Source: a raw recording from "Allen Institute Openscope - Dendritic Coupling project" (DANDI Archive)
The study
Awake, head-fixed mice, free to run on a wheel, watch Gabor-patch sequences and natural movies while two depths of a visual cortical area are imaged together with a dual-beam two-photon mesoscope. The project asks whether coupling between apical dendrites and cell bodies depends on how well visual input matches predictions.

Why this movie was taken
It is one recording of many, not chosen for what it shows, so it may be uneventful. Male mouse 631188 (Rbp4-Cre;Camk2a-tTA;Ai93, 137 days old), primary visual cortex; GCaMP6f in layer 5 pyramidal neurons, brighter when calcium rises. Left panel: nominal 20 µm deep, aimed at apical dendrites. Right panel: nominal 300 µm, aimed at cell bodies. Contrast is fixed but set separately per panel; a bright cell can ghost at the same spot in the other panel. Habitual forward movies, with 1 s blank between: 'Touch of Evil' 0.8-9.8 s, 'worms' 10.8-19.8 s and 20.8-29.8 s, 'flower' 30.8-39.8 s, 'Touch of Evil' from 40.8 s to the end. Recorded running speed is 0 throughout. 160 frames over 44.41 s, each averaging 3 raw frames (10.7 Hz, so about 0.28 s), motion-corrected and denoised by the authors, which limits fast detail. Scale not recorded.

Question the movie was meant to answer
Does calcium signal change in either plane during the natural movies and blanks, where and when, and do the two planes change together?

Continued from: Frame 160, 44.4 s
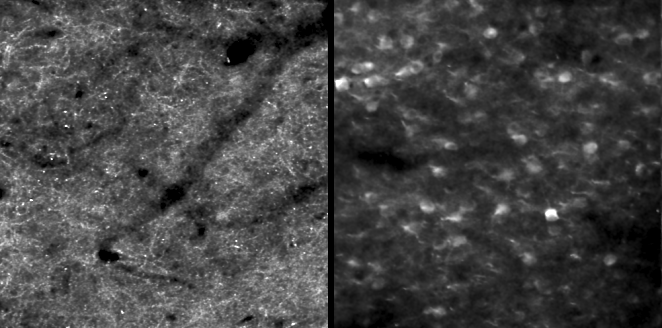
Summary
Layer 5 pyramidal neurons receive local drive near their cell bodies and long-range drive in their tufts. Spikes travelling up the trunk, or dendritic calcium spikes, can link the two. For most of this recording the population was quiet, with single somata bursting at different times (0.6, 8.4, 12.8, 22.3 and 27.1-27.9 s) and tuft branches igniting briefly as sets (4.2, 8.1, 11.2, 14.0, 27.4-27.9 and 39.9 s), usually with a deep cell rising within a step.

The exception followed "flower" onset. Superficial puncta brightened at 31.3-31.8 s with a few deep cells, branch groups and more deep cells joined region by region, and both planes peaked together at 33.0 s. By 33.2 s branches and most of those deep cells were dimming while the central angular soma became intense. Sparse firing then resumed.

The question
Partly answered. Calcium changes in both planes during movies, with little during blanks: mainly one soma at 30.2-30.4 s. The planes often change together, most broadly at 32.1-33.2 s. The best local matches are the soma below the deep vessel with one set of edge branches, at 8.1 s and again, weaker in both, at 11.2 s; and two somata bursting in sequence at 27.1-27.9 s, each with its own branches. A soma also rises about one step behind the tuft event of 39.7-39.9 s. They diverge too: the vessel-side soma bursts with branches at 4.2 s but without them at 5.3 s, another soma bursts at 22.3 s with only a ghost above it, and the angular soma rises at 33.2-33.5 s as branches fade. That asymmetry resembles sparsely labelled layer 5 cells in mouse visual cortex, where nearly all tuft events had a somatic partner but about 40% of somatic events did not reach the tuft [PMC6974354]. No branch was traced to a soma and no leading compartment was established. The movie supports frequent co-activity and some good candidate pairs, not proven coupling within cells.

Mean brightness of the two planes also rises and falls together (correlation 0.84), but crosstalk and shared motion could contribute. Repeats gave little locking: the active upper-cluster cells differed between the two "worms" showings. The vessel-side soma did fire 3.1 and 3.3 s into the two "Touch of Evil" showings.

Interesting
1. Recruitment spread in stages after "flower" began: puncta, then branch groups by region, then near-synchrony in both planes. Axonal or feedback input might build until dendrites fire. I am confident of the sequence but unsure of its cause, because it happened once. Two other recordings of this mouse, in primary visual cortex on another day and in the lateromedial area, showed their largest tuft activity outside the first seconds of "flower", which argues against a fixed onset response. Interictal events are unlikely: none were seen in 11 mice of this genotype without germline recombination [PMC5604087]. Repeat "flower" many times with pupil tracking, labelling feedback axons separately.

2. The soma below the deep vessel and one edge tuft were co-active twice, about three seconds apart, and it was the only deep cell that rose at both moments. They may be one neuron, or two cells sharing input. Confidence is moderate. Fill this cell sparsely and trace its tuft while imaging both depths, then count bursts with and without tuft calcium.

3. Thin processes often cleared calcium before somata, as at 8.7-8.9, 28.5 and 40.2 s, although at 33.2 s several somata fell as fast as the branches. Higher surface-to-volume ratio would explain the usual order, and slower somatic kinetics are reported [PMC6974354]. This would make compartments appear uncoupled after a shared event and could mimic tuft-first order. Fit decays after spikes evoked in a patched cell, then compare inferred events instead of raw brightness.

